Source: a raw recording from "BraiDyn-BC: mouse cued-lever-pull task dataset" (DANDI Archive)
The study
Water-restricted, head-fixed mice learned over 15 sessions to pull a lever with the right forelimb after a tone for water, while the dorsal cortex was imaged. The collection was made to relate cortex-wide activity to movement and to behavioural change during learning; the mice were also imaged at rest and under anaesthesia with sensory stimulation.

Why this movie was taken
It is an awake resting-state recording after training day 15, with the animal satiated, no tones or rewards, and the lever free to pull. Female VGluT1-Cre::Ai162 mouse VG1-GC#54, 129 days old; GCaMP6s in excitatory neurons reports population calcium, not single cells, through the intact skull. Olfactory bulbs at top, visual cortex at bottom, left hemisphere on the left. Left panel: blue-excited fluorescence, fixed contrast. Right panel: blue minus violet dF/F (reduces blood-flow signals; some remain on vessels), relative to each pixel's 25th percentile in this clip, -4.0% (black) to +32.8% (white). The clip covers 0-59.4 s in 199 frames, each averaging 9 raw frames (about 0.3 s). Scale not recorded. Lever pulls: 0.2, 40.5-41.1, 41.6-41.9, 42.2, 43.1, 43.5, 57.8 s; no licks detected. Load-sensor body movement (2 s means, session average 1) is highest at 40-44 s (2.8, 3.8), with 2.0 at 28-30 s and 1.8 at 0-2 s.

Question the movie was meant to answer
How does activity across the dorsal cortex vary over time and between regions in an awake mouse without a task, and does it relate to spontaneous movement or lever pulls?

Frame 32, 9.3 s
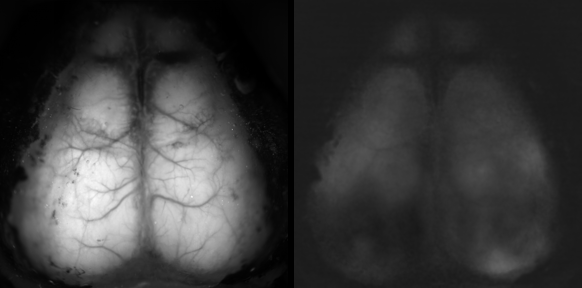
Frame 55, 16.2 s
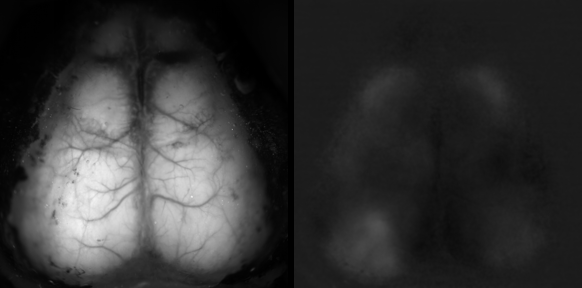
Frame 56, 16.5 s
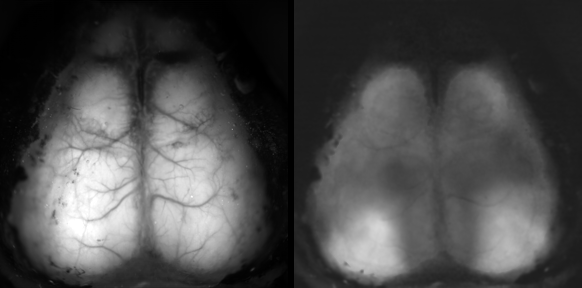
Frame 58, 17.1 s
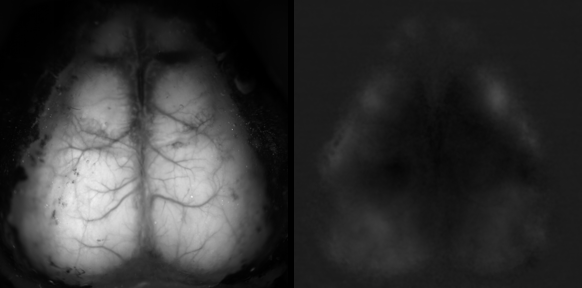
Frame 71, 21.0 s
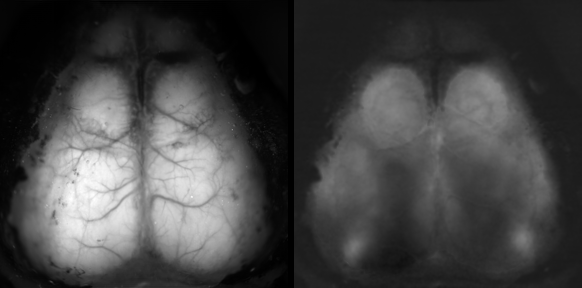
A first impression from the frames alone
Visual events may recur at a near-regular 5-6 s spacing until the lever-pull cluster breaks it. Seen and timed in the notes: visual cortex brightens at about 6.0, 11.1, 16.5, 22.5, 28.2, 34.8 and 39.6 s, so intervals are 4.8-6.6 s. During and after the 40-44 s movement the spacing loosens (47.4, 50.7 and 59.1 s). The notes treat these as separate events and do not test their timing. Established: slow fluctuations of cortical excitability and arousal occur in quiet rodents. Inference: a slow arousal or thalamocortical cycle may set when visual cortex can fire, and movement may reset it. Weakness: further visual events at 31.5 and 37.2 s do not fit, and seven chosen events in 40 s can look regular by chance.

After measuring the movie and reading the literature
Visual-cortex flashes unusually evenly spaced in one minute
In one minute of rest in one mouse, the eight largest brightenings of the visual cortex were spaced more evenly than chance models predict, but this did not clearly repeat in other recordings and no cause could be tested.

The boldest claim kept: in 1 of 1 rest clips from this mouse, the eight largest visual-cortex events are spaced more evenly than chance models predict. It is unrepeated in 5 other movies, and its cause is untested. The test it needs, the full 10 min session with eye video, could not be run here.

Seen. Visual cortex of both hemispheres brightens repeatedly. Five events (11.1, 16.5, 22.5, 39.6 and 50.7 s) are brief flashes with similar maps. The first reader's list of seven mixes these with a broad movement event at 28-30 s, a left-sided bump at 6.0 s and a weaker event at 34.8 s, and leaves out an equally high peak at 31.5 s. Adding the two omitted times raises interval CV from 0.12 to 0.36.

A fixed 10% prominence threshold still gives 8 events with intervals of 3.6-7.5 s and CV 0.22. Corrected for scanning thresholds, this gives p=0.004 and 0.001 against phase-randomised surrogates, 0.016 with sizes shuffled and 0.027 with random times. This went against my first verdict. On the other side, other thresholds give p=0.02-0.17, the eight events are of different kinds, and a periodic grid for sharp onsets gives p=0.15-0.20 with two grid points empty. The flat autocorrelation proves little: a planted 5.7 s rhythm with 0.3 s jitter was detected in 8% of control runs.

No movie clearly repeats it. The same mouse in two task clips gives corrected p of 0.06-0.90, GC124 at rest 0.34-0.97, GC52 at rest has too few events, and GC52 in the task passes two nulls (0.014, 0.049) but not the third (0.87). The clip was chosen because it looked regular, so its p values are optimistic.

The reset idea is not supported: the four flashes before 40 s predict 51.0 s and the next came at 50.7 s, but that is one case.

Could processing have made it? Averaging to 0.3 s rounds intervals and blurs widths; a one-minute excerpt can make chance look regular, which I consider the main risk. Blue-minus-violet subtraction is an unlikely cause, since flashes are in the raw panel. Wide-field imaging sums depth and scattered light, and corners beside visual cortex brighten 5-9%, so exact borders are unsafe.

Separately seen: 16 of 18 flashes in three clips of this mouse fall in below-median movement, weaker with other detectors; 0 of 3 clips from two other mice have such flashes.

Nearest paper opened is PMC10592480, which describes resting activity in visual cortex. What would be new is only the even spacing.

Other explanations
(1) Loose, rest-specific quasi-period or refractory interval of about 5-6 s in visual cortex: about 20%. For: corrected p=0.001-0.027. Against: threshold dependence, mixed event kinds, no clear repeat. An arousal or thalamocortical origin is untested.
(2) Flashes locked to saccades or blinks, with spacing following eye behaviour: about 10%. For: bilateral, brief; V1 responds to saccades in TTX-blinded mice, and head-fixed mice make 3.1 per minute, against 5 flashes here in 59 s. Not testable without eye video.
(3) Periodic light or device: about 2%. Darkness in Methods, M2 hardly changes at three of five flashes, irregular in other sessions.
Movement reset, a separate claim: not supported, n=1. A line through only the four flashes before 40 s (period 5.72 s) predicts 51.0 s; the flash came at 50.7 s, one frame early. Spacing around the bout does loosen (7.5, 3.6 s), as the reader said.
Interictal-like events of GCaMP lines as the flashes' origin, a separate question: possible. For: brief, >10% dF/F, bilateral, one mouse of three, and published rate 0.1-0.5 Hz with characteristic spacing. Against: published events favour antero-lateral cortex and are often absent in visual cortex; the source paper says its animals showed none. 0.3 s frames cannot measure width.

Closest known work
Nearest: PMC10592480 (passages opened): wide-field imaging of awake mice; ongoing activity in frontal, lateral somatosensory and visual cortex during rest with minimal motion. Same: visual-cortex events at rest. Differs: no 5-6 s spacing in the passages read. Left as new: only the even spacing in one clip, unrepeated.
PMC5604087 (passages opened): brief large bilateral events in some GCaMP6 mice with characteristic spacing at 0.1-0.5 Hz; differs in location (antero-lateral) and genotype.
PMC9534749 (passages opened): V1 saccade responses without retinal input; differs: electrophysiology, no rhythm.
PMC10506534 (passages opened): saccade-responsive visual neurons; differs: two-photon cells, visual stimuli.
PMC5105162 (not opened; abstract): pupil and neuromodulator fluctuations in quiet waking; differs: no visual event timing.

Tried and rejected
My first draft called the rhythm not real; the threshold-corrected surrogate tests went against that, so I now say cannot tell. Its autocorrelation argument is dropped: the planted-rhythm control shows that test misses jittered cycles. Its map correlations, dark-corner statement and reset test were corrected. Global light, image shift, saturation and repeated frames checked.
Movement: 16 of 18 flashes over 3 clips of this mouse fall in below-median movement bins (5/5, 8/10, 3/3; p=0.0002). The width rule favours still periods; with plain sharp rises it is 18/30 (p=0.03), 18/26 (0.006) and 15/17 (no shift of 20000 as extreme), and day 1 alone gives p=0.38, 0.23 and 0.05.

